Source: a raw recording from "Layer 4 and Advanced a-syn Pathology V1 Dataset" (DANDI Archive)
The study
The authors inject alpha-synuclein preformed fibrils, which seed Lewy-like aggregates, into mouse primary visual cortex (V1) and image neuronal calcium there months later. The files do not say whether this mouse got fibrils or was a control.

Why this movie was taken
It is one of many recordings made to follow layer 4 activity 3-6 months after injection; this one is at 6 months, in live Scnn1a-Cre:GCaMP8s mouse 1845. The run is labelled DG, read as drifting gratings; stimulus times are not stored. Two-photon imaging of GCaMP8s, mainly in layer 4 excitatory neurons, brighter when they fire; aggregates are not labelled. Left: fluorescence. Right: same field, rise above each pixel's 30th percentile in this clip, 0% (black) to +116% (white); fine speckle is noise, embossed edges are tissue motion. The clip is a 59.6 s excerpt (raw frames 282-881 of 1500, 10 Hz), 4 raw frames averaged per frame, 0.4 s apart, so fast events are blurred. Frames were rigidly aligned and smoothed; bleaching was not corrected. Contrast is fixed; scale unknown; the picture may be rotated or mirrored. The excerpt was not chosen for its content and may be uneventful.

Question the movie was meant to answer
Which neurons in the field change their calcium signal during a visual stimulation run, when, how strongly, and are any changes shared between cells?

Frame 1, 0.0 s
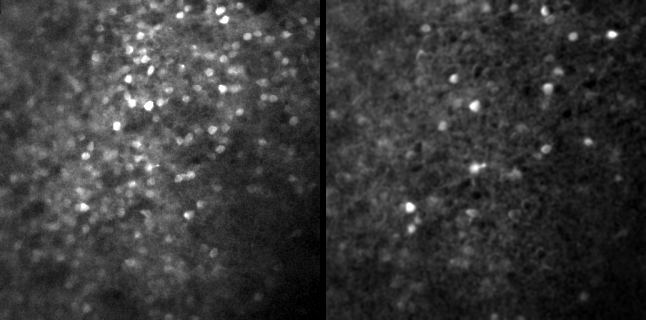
Layer 4 of this mouse's visual cortex is in a sparsely active state as the clip opens. Roughly a dozen cell bodies stand well above their own 30th-percentile baselines, scattered among many quieter neighbours. In one, the calcium rise extends from the soma into a short adjoining process, probably a proximal dendrite. Many somata with strong raw fluorescence show little rise, so their brightness more likely reflects indicator level or resting calcium than current firing.

Scnn1a-Cre directs GCaMP8s mainly to layer 4 excitatory neurons, which in V1 receive visual input from the thalamus and pass it to other layers through local recurrent circuits. When such a neuron spikes, voltage-gated channels admit calcium, which binds GCaMP and brightens it; the signal then fades as calcium is cleared. In mouse V1, drifting gratings typically drive different subsets according to orientation and direction, while arousal and locomotion can shift many cells together.

The run asks which neurons respond, and whether they do so jointly, six months after injection. Seeded alpha-synuclein could disturb synapses and excitability, but neither treatment nor aggregates can be read here. Without stimulus times, these active cells could be responding to a grating, firing spontaneously, or still decaying from earlier spikes.

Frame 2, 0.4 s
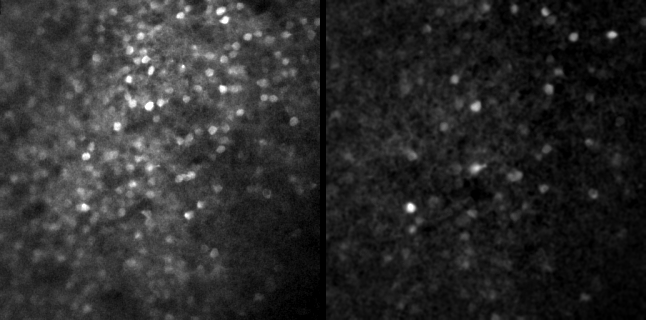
The active layer 4 neurons are mostly losing signal rather than being joined by a new wave of firing. Several somata that stood out at the start are dimmer but still above baseline, as expected if spiking slowed and calcium was being pumped out while GCaMP8s released it. The decline is uneven: one soma remains near the top of the scale (115% to 104%), so it probably fired more recently or is still firing. The neuron with the lit process keeps about three quarters of its somatic signal, but the process loses about 40%, so the thinner compartment dims faster, as a dendrite with more surface per volume would if calcium were being extruded. A few other cells, among them a faint one near that neuron, rise slightly, too little to call responses from one frame.

The tissue between somata also dims across much of the field. That could be a shared fall in neuropil activity, but the embossed edges at the start have largely gone, so brain movement through the focal plane may explain part of it, including some of the somatic dimming. A common end to a visual response therefore cannot be claimed.

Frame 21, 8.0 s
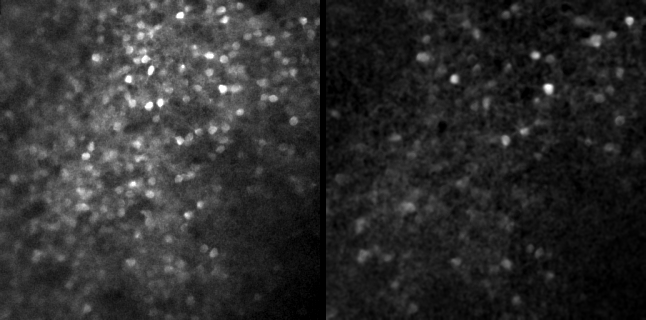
The active set of layer 4 neurons turns over within about eight seconds, while overall activity stays sparse. The strongest soma at 0.4 s re-brightens to near its starting level by 2.4 s, then declines over the next several seconds, and the neuron with the lit process fades in both compartments over a similar time. Short bursts interrupt this: one neuron flares at 0.8 s, and two well-separated ones climb to near the top of the scale together at 5.2 s, one of them for under a second. Tissue signal is also raised at 5.2 s, so a shared input or a small focal shift could contribute to that pairing.

Meanwhile one neuron rises from 1.6 s, is saturated by 2.0 s and is still near the top of the scale at 8.0 s. In mouse V1, GCaMP8s loses half its response in about 0.14 s once a grating ends (PMC10060165), so this cell has probably kept spiking or bursting. A second neuron stays raised throughout, with peaks at 2.4 and 6.8 s, and a third flickers at 2.4 and 4.0 s before its main peak near 7 s. By 8.0 s two neighbouring somata have newly lit up, along with cells near the field edge.

Their overlap could reflect shared tuning, recurrent input or chance, but the staggered onsets argue against one field-wide response. Successive gratings recruiting different subsets would fit, as would spontaneous firing.

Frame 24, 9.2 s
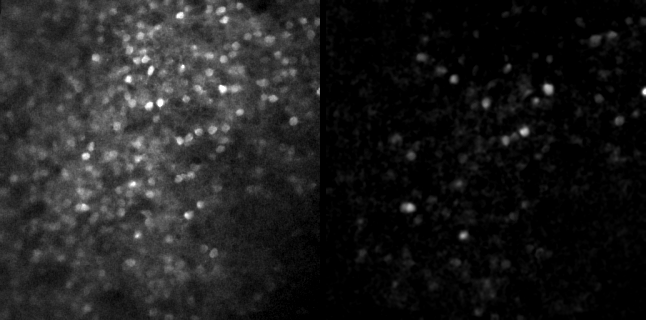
Layer 4 activity passes to a partly new set of neurons within about a second. One neuron with little signal at 8.0 s rises sharply by 8.4 s, peaks near 8.8 s and stays raised at 9.2 s, as expected from a short spike burst with GCaMP8s still clearing. Another, only weakly raised at 8.0 s, climbs over the same interval, peaks at 8.8 s and then dims.

In the neighbouring pair, one soma overtakes the other, which fades, and a third soma between them rises briefly at 8.8 s. These adjacent cells therefore overlap without sharing a time course. The long-lasting neuron dims a little but stays active, which supports continued firing.

The near-coincident onsets could mark a grating onset, local recurrent drive or chance. Tissue signal rises across the field at 8.8 s and falls steeply by 9.2 s, so shared neuropil activity or focal movement may exaggerate the somatic peaks and declines. A very bright cell at the field edge may have partly moved into view.

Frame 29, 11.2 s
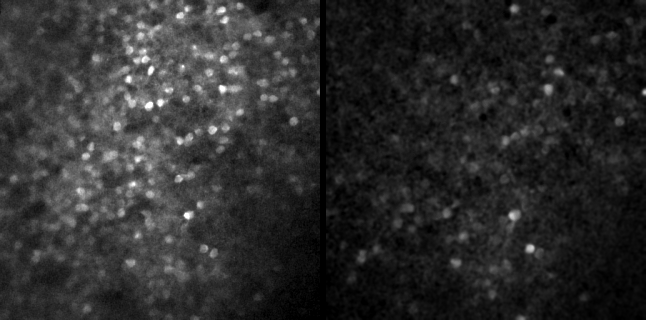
Layer 4 activity again moves to different neurons, this time one after another. In the adjacent pair, the stronger soma fades over two seconds while its partner rises again at 9.6 s, stays raised until 10.8 s, then drops by 11.2 s, so these neighbours still fire on separate schedules.

Further away, one neuron flares near 10.4 s and is gone by 11.2 s, probably after a brief burst. Another soma brightens at 10.8 s and more strongly at 11.2 s. Next to it in time, a neuron with little signal at 10.8 s rises steeply by 11.2 s, with a faint signal in an adjoining process, probably a dendrite carrying back-propagating spikes or synaptic calcium.

The tissue between somata also rises, dips at 10.8 s and rises again at 11.2 s. Shared neuropil drive could do this, but some somata fall below baseline as it happens, so focal movement may contribute. The late onsets could mark a new stimulus or spontaneous firing.

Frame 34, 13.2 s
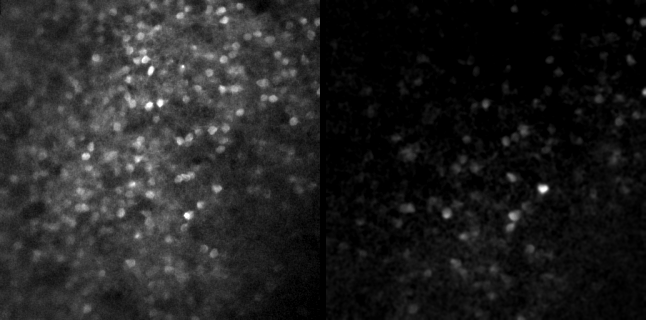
Layer 4 activity hands over again, and the clearest new response builds in steps. One neuron that was silent at 11.2 s shows a modest rise by 12.0 s, holds it, then jumps near the top of the scale at 13.2 s, probably because sparse spiking gave way to a burst. The surrounding tissue dims during that jump, so a general brightening cannot explain it.

The neuron with the faint process at 11.2 s loses much of its signal by 12.0–12.8 s, then partly recovers at 13.2 s as a small soma beside it brightens; that cell may have contributed to the apparent process. Another soma active at 11.2 s fades by 12.4 s, while one further away strengthens at 12.8 s and stays raised.

A separate soma flares only at 11.6 s, when tissue signal also peaks, so a brief burst or focal movement is possible. These differing schedules again show overlap without one shared response.

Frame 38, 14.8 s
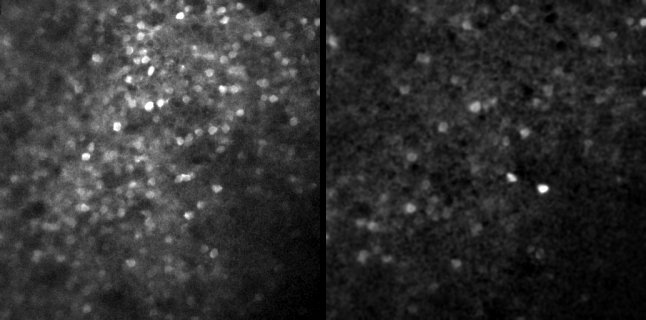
Layer 4 activity passes to another subset while one neuron keeps firing. The neuron that jumped at 13.2 s dims by 14.0 s, then climbs back to the top of the scale by 14.8 s, most simply explained by a second burst adding calcium before the first had cleared. The neuron with the apparent process, its small neighbour and another active soma fade over the same interval, as expected once spiking slows.

Two somata replace them on different schedules. One is faint at 14.0 s, clearly raised by 14.4 s and stays bright; the other, near the re-bursting neuron, stays weak until a steep rise at 14.8 s. The first began before the surrounding tissue brightened, so its response is the more secure.

At 14.8 s tissue signal rises across the field, with several further somata. Shared visual or arousal-related input could do this, but some somata fall below baseline, so movement through focus probably contributes.

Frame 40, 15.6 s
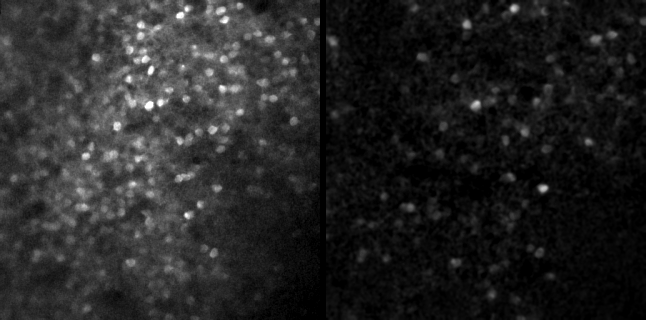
Layer 4 returns to sparse, cell-specific activity as the shared tissue rise of 14.8 s collapses. Signal between somata falls through 15.2 s and further by 15.6 s, and many weakly raised somata fade with it. Either neuropil input ended or the tissue moved back through focus; a band in mid-field dropping to baseline or below fits movement at least in part.

Against that decline, the re-bursting neuron loses about a third of its signal by 15.2 s, then holds it while the tissue keeps dimming, probably because it is still spiking at a lower rate. The soma beside it loses half its signal by 15.2 s, so its steep rise was either a short burst or inflated by movement. Another soma, already raised at 14.8 s, dims with the tissue and then steadies.

Near one edge of the field, one soma strengthens by 15.2 s and stays raised, while a second climbs mainly by 15.6 s to match the re-bursting neuron. General brightening cannot explain these rises, so new firing is likely, though a focal shift remains possible. Their staggered timing does not establish a common trigger.

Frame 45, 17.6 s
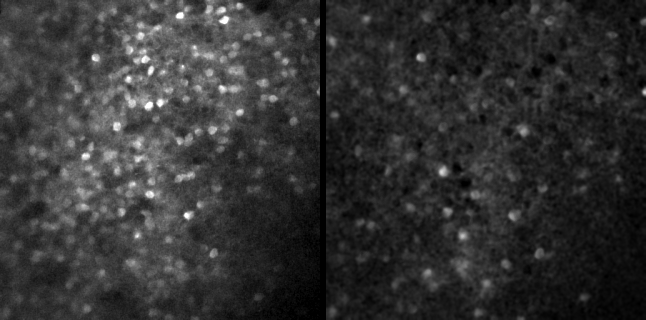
Layer 4 replaces most of its active set again as the surrounding tissue goes from quiet to broadly raised. Tissue signal reaches its low at 16.0 s, then climbs to about 19% above baseline by 17.6 s. Shared neuropil input is possible, but several somata, mainly in the upper and middle field, sink below baseline during the climb, so movement through focus probably contributes.

The re-bursting neuron dips at 16.0 s, recovers by 16.4 s and then fades to about a third of its peak by 17.2 s, as expected once its spiking thins out and calcium clears. Another neuron bright at 15.6 s fades sooner, from 16.4 s.

Their successors start at different times: one peaks near 16.8 s, another appears then and peaks at 17.2 s, and a third strengthens gradually to 17.6 s. A fourth, silent at 17.2 s, jumps by 17.6 s, suggesting a burst; darkened tissue beside it leaves displacement possible. This again looks like overlapping individual responses, although a common input beneath them cannot be excluded.

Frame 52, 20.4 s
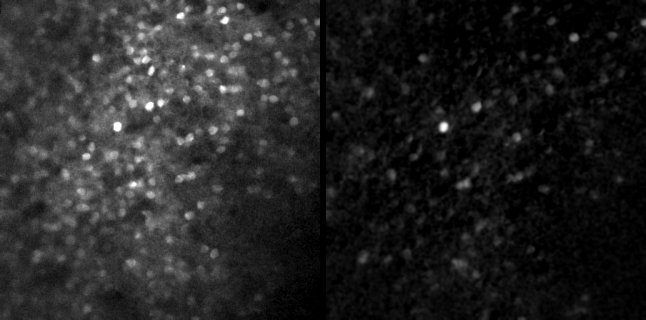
Layer 4 recruits a new subset almost together, then its members separate in time. At 18.0 s several somata rise at once: one strongly, a row of neurons beside it, and a group toward the field edge. This near-shared onset would fit a grating onset or recurrent drive. However, tissue signal is also raised, and edge artefacts at 18.4 s show movement, so part of the apparent synchrony may be focal.

The strong neuron dips at 18.4 s, is at the top of the scale by 19.2 s and remains bright at 20.4 s, probably through repeated spiking. Its neighbour builds more slowly, peaking at 19.6 s, while the edge group is already fading. Another small cluster, not evident at 18.4 s, is clear by 19.2 s, peaks at 19.6 s and then weakens.

Tissue signal falls steeply to 20.4 s as the strong soma persists, so general brightening cannot explain its response. The neuron that jumped at 17.6 s had already dimmed by 18.0 s, consistent with a brief burst or displacement.

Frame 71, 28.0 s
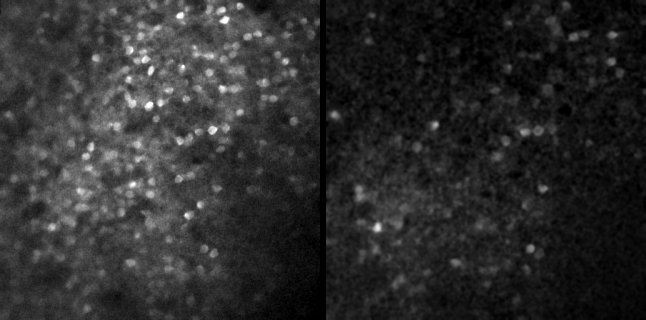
Layer 4 combines brief responses with a few sustained ones while shared tissue signal swings beneath them. The dominant neuron of 20.4 s decays to a weak rise by 22.4 s as a soma below it flares, then jumps again at 22.8 s and fades through 24.8 s, so it probably fired a second burst rather than continuously. That second burst comes with a group near one field corner and scattered cells elsewhere, which rise together with part of the tissue at 22.8 s; common visual or recurrent drive would fit, or focal movement.

One neuron to the side of the main cell band builds from 22.8 s to a peak near 25.6 s, then declines. Two others deeper in the field stay raised from 22.8 to 26.8 s. The strongest soma at 25.2 s is one that was active at 11.2 and 13.2 s: it is silent through 24.0 s, bright from 24.4 to 25.6 s and silent again by 26.8 s. At 25.6 s tissue signal sinks below baseline almost everywhere while resting somata keep their contrast, so these responses are clearly cell-specific and a gross focal shift is unlikely.

By 28.0 s tissue brightens again, mostly on the side where a previously quiet soma jumps, probably bursting. A sharply darkened soma elsewhere suggests that movement contributes. Tissue lows at 16.0, 21.2 and 25.6 s fall at uneven intervals and cannot be tied to gratings.

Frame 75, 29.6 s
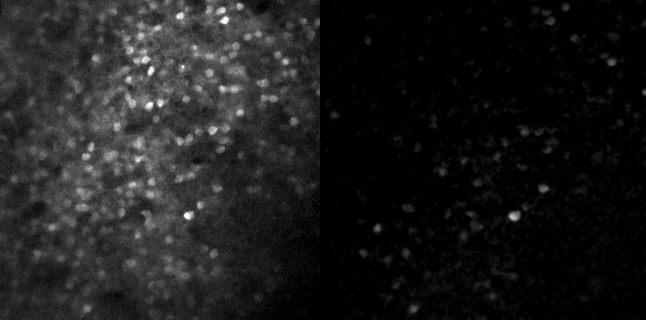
Layer 4 shifts from a small cluster of active neurons to one strong responder as the shared tissue signal collapses. The neuron that jumped at 28.0 s stays bright through 28.8 s, then fades but remains raised at 29.6 s, so it probably spiked for about a second before calcium clearance took over. A few somata near it strengthen together at 28.8 s, and some persist at 29.2 s before weakening. Common local input could do this, although tissue signal also peaks at 28.8 s.

By 29.6 s tissue signal is near or below baseline almost everywhere, yet a neuron with little rise at 29.2 s jumps to become the strongest in the field. It is the same soma that stood out at 25.2 s, so the circuit is re-engaging a repeat responder, about four seconds later. General brightening cannot explain that, and a fresh burst is likely. A preferred grating returning would fit, but so would intrinsic bursting or chance.

Tissue signal also fell at 28.4 s and rebounded at 28.8 s. Such fast, irregular swings argue against one slow recurring input.

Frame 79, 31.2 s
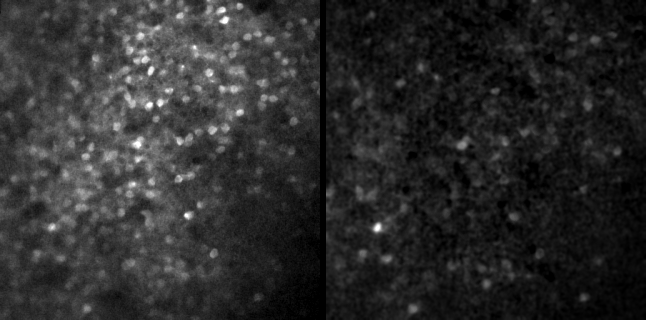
Layer 4 returns its strongest response to a neuron that was active moments earlier. The neuron that jumped at 29.6 s fades step by step to about half its peak, as expected once a burst ends and calcium is cleared. Meanwhile the soma that burst at 28.0–28.8 s, down to a moderate rise at 29.6–30.0 s, strengthens at 30.4 s and climbs to near the top of the scale by 31.2 s, probably because repeated spiking adds calcium faster than it is removed. Its climb began while tissue signal was about 10% below baseline, so it is cell-specific, although most of the rise came as the tissue recovered. Re-engaging the same cell within about two seconds could reflect its preferred stimulus or continuing local drive. A soma beside it builds more weakly, while another close by stays steadily raised.

Tissue signal returns across the field at 30.8 s and persists at 31.2 s, when a mid-field neuron newly jumps. Visual or arousal-related input could be recruiting neuropil, but scattered darkened spots leave focal movement possible, so this last onset is less secure.

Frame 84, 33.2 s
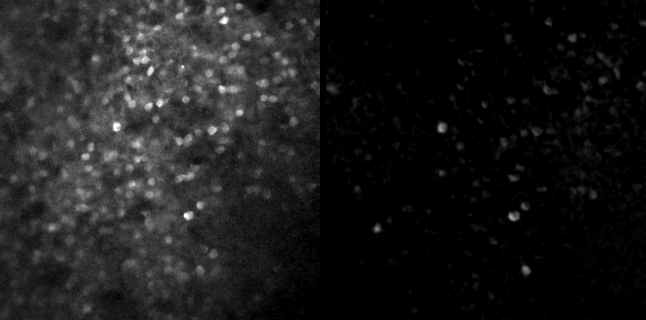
Layer 4 narrows from broad, weak activity to a few separate responders as the shared tissue signal rises and then collapses. The neuron near the top of the scale at 31.2 s holds there through 32.0 s, so it probably kept spiking, then fades to a moderate rise by 33.2 s as calcium clears. The mid-field neuron that had just jumped slips slightly while its surroundings are still brightening, then falls to half by 32.4 s, which fits a brief burst, although a dark spot beside it leaves displacement possible.

Tissue signal peaks around 31.6–32.0 s, then falls to baseline or below almost everywhere. Embossed edges at 32.0–32.4 s show movement, so neuropil activity alone cannot explain the swing.

Against that fall, a soma toward one side of the field rises at 32.4–32.8 s and then weakens. Two earlier responders then re-engage together at 33.2 s: the neuron that dominated at 20.4 s jumps from barely any rise, and the deeper neuron that stood out at 29.6 s, faint at 32.8 s, more than doubles. General brightening cannot explain these responses; a shared trigger for the last two is possible but unproven.

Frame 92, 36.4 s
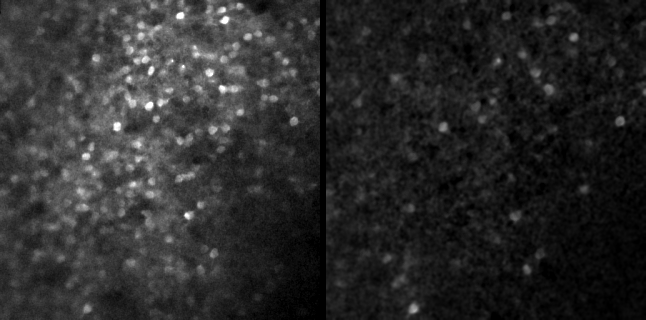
Layer 4 loses signal across the whole field, then recruits a cluster and re-engages neurons that were active moments earlier. From 33.6 to 34.0 s the resting somata and the tissue between them dim by nearly the same fraction, about 17% at the low point, while the pattern of cells stays the same. A stop in firing or a change of focal plane would not do that neatly, so part of this apparent silence is probably a general loss of light, for example absorption by blood. Through it, one soma bright at 33.2 s strengthens further at 33.6 s, so it was probably still spiking; it then weakens in steps.

A mid-field neuron loses most of its signal by 33.6 s, rises again by 34.8 s and peaks at 36.0 s. Close to it, several somata appear from 34.4–34.8 s, peak around 35.2–35.6 s and fade by 36.4 s. Their near-shared onset fits common visual or recurrent input, but the whole field brightens at the same time, which may exaggerate it.

Deeper in the field, a soma bright at 33.2 s fades and jumps again at 36.0 s, probably a second burst, just after its neighbour peaks and fades. At 36.4 s broad tissue signal returns as a soma toward one side newly jumps and another near the edge strengthens, making these rises less secure.

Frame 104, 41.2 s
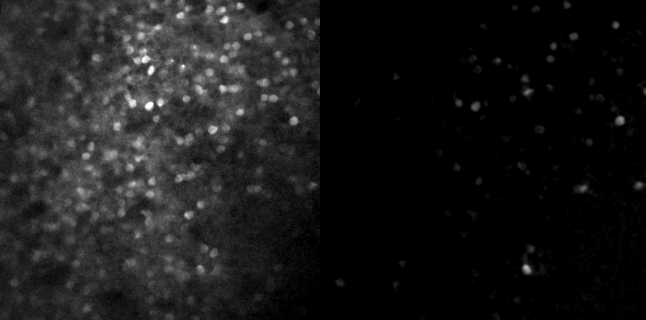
Layer 4 neurons across the field share the clearest onset so far. Two nearby cells, weakly raised at 37.2 s, reach the top of the scale by 38.0 s. In the same interval, while tissue signal falls, at least four others jump: one in the upper field, two near its upper edge and one far away in the lower field. This spread favours common visual or recurrent input over a purely local link, although six cells is a small fraction of the field. The pair then diverges: one has lost nearly half its signal by 39.6 s, while the other, a repeat responder since the start, stays near the top until 40.0 s and then drops. In other V1 recordings GCaMP8s halves within 0.7 s even in the slowest cells (PMC10060165), so this suggests continued firing. Embossed edges at 38.0 s may exaggerate the onsets, but persistence as tissue dims makes a purely focal change unlikely.

Deeper in the field, one soma builds from 38.8 s and peaks near 39.6 s. As it fades, the neighbour that burst at 36.0 s jumps again at 40.4 s, so adjacent cells can also fire in succession.

By 41.2 s tissue is at or below baseline almost everywhere, yet that neighbour stays bright, and a soma toward one side, raised at 36.4 s, strengthens again: both are cell-specific.

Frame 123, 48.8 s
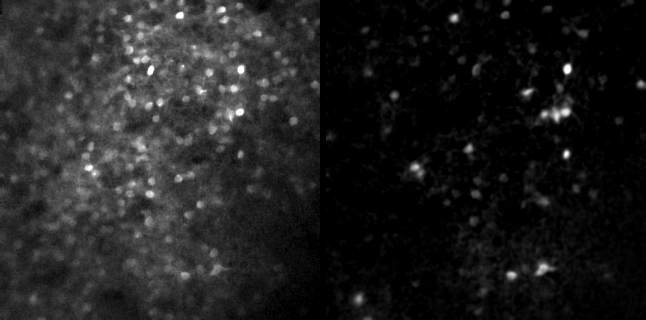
Layer 4 builds from scattered single responders to its most sustained shared response so far. Between 41.6 and 44.8 s several cells take turns: one side neuron peaks at 42.0 s, another climbs to a maximum at 44.0 s and stays raised, and the deep repeat responder bursts again at 43.2–44.0 s.

Recruitment then accelerates. By 45.6 s three well-separated neurons are near or above 100%, one of them the first of a nearby trio; the other two trio members follow, one at 46.0 s and the last climbing until 47.6 s. All three remain strongly raised at 48.8 s, far longer than GCaMP8s normally takes to decay, so they probably kept spiking under common visual or recurrent input. Resting neighbours hold their appearance and tissue is below baseline at 47.6 s, so neither general brightening nor a change of plane explains this. The staggered start suggests spreading or individually timed drive. The upper-field and deeper neurons of 45.6 s have mostly faded by 46.4 and 47.6 s, as after short bursts.

Frame-to-frame brain jitter through this period is roughly three times its earlier level, so the mouse was probably moving, and arousal is one candidate for the shared drive. By 48.8 s diffuse signal beside the strongest trio cell resolves into soma-like spots, probably neighbours recruited later, a small cluster toward the opposite side strengthens and two deep cells appear, one with short processes.

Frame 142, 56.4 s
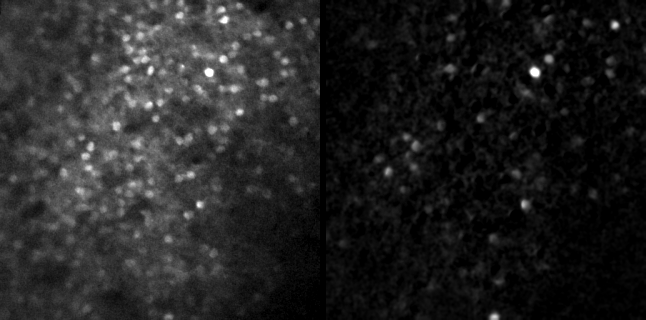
Layer 4's sustained activity passes from the three-cell group to the small cluster on the opposite side, then to new strong responders. That cluster's main neuron is above 100% from 49.2 s, holds there while tissue falls below baseline almost everywhere at 50.0 s, and stays that bright through 54.0 s before fading, so it probably kept spiking for about five seconds. A dimmer soma beside it swings with the surrounding tissue but partly follows this course, perhaps through shared input or overlapping signal.

The earlier group ends unevenly: its strongest member and one other have faded by 50.0–50.4 s, while the third declines more slowly to about 52 s. A smaller soma beside the strongest member flickers on through 54.0 s. The deep cell with processes dims by 50.4 s and recovers at 50.8–51.2 s, but the whole field brightens in the same step, so its recovery may be partly optical. Near the opposite edge another neuron climbs to a peak at 52.0 s.

Between 54.0 and 54.4 s an upper-field neuron jumps from a weak rise to saturation and holds through 56.4 s, as surrounding tissue dims. A second cell toward the edge jumps in the same step and peaks at 55.2 s, while a soma near the first builds later, to 56.0 s. Common input is plausible for the two simultaneous onsets, but a grating onset remains unproven.

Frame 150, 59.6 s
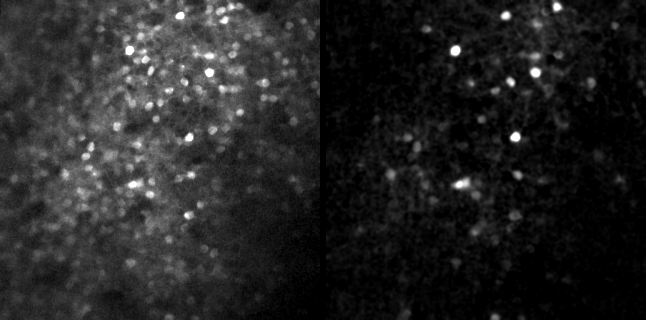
Layer 4 ends the clip with its most widely distributed shared recruitment. At 57.6 s tissue falls below baseline almost everywhere, while the strong neuron of 56.4 s persists. It has stayed at or near saturation since 54.4 s and remains so at 59.6 s, so it has probably kept spiking for about five seconds.

At 58.0 s an upper-field neuron and an elongated signal deeper down, probably two touching somata, begin rising. Both are strong by 58.4 s, together with two cells near the upper edge. These rises start against dark tissue, so general brightening cannot explain them. Their separation favours common visual or recurrent input over one local cluster.

A mid-field neuron, weak at 58.4 s, jumps at 58.8 s and saturates by 59.2 s, as another between it and the upper cells also climbs. Thin processes near it show briefly, probably dendrites carrying calcium, though their owner is uncertain. Tissue signal also rises then, so neuropil drive may follow, or focal movement may contribute. A grating onset near 58 s would fit, but only stimulus times could confirm it.

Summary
Scnn1a-Cre layer 4 neurons turn thalamic and recurrent input into spikes, which admit calcium and brighten GCaMP8s. Throughout this minute, small, changing subsets were active among many quiet cells. Some neurons flared for about a second, such as those at 5.2 and 8.8 s. Others far outlasted the indicator, whose response halves in about 0.14 s in mouse V1 (PMC10060165): one was raised from 1.6 to 11.6 s, another from 49.2 to 54.0 s. The same cells often returned. One deep neuron peaked nine times between 5.2 and 43.2 s, at uneven intervals of two to eight seconds.

Most handovers were staggered, but cells also joined in groups: around 18–19 s, six at 38.0 s, a trio recruited between 45.6 and 47.6 s, and separated cells from 58.0 s. Tissue signal swung repeatedly without a regular rhythm and fell about 12% from the first ten seconds to the last. Neuropil activity, movement and whole-field dimming, as at 34.0 s, probably all contribute, so dark tissue is not proof of neural silence.

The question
The movie answers this partly. Individual layer 4 neurons clearly change at different times, many approaching or reaching the +116% display limit, so the largest amplitudes are unknown. The strongest cell-specific examples are at 13.2, 25.2, 29.6, 50.0 and 57.6 s, when surrounding tissue was dim. Some changes look shared, but the evidence is modest. If each cell's onsets are shifted independently in time, only the groups near 2, 18–19 and 58.4 s reach the size chance gives in one clip in twenty, and the first two came with raised tissue signal. A spontaneous-activity clip from another mouse contains a comparable group, so such groups do not require gratings. Without stimulus times, visual responses and tuning cannot be identified; without treatment identity or aggregate labelling, nor can any effect of alpha-synuclein.

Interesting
First, some neurons stay raised for several seconds, notably at 46.0–49.2 s and 49.2–54.0 s. The trio began while brain jitter was about three times its earlier level, so movement-linked arousal joins sustained grating drive, recurrent persistence and slowed calcium clearance as explanations. I am confident of the duration but unsure of the cause. Stimulus-aligned imaging with running speed and simultaneous cell-attached recording would separate these.

Second, adjacent cells sometimes activate in succession: one deep soma faded after 39.6 s as its neighbour jumped at 40.4 s. Different tuning, inhibition or chance could explain this; confidence in any circuit link is low. Repeated direction trials, shuffled controls and single-cell photostimulation could test it.

Third, some somata remain bright in raw fluorescence while showing little rise, including at 0.0 and 36.4 s. They may have high indicator expression, raised resting calcium or steady firing hidden by the percentile baseline. The pattern is fairly secure, its meaning is not. Calcium-lifetime imaging or a calcium-insensitive reference fluorophore, with later histology for nuclear filling and aggregates, could distinguish these.

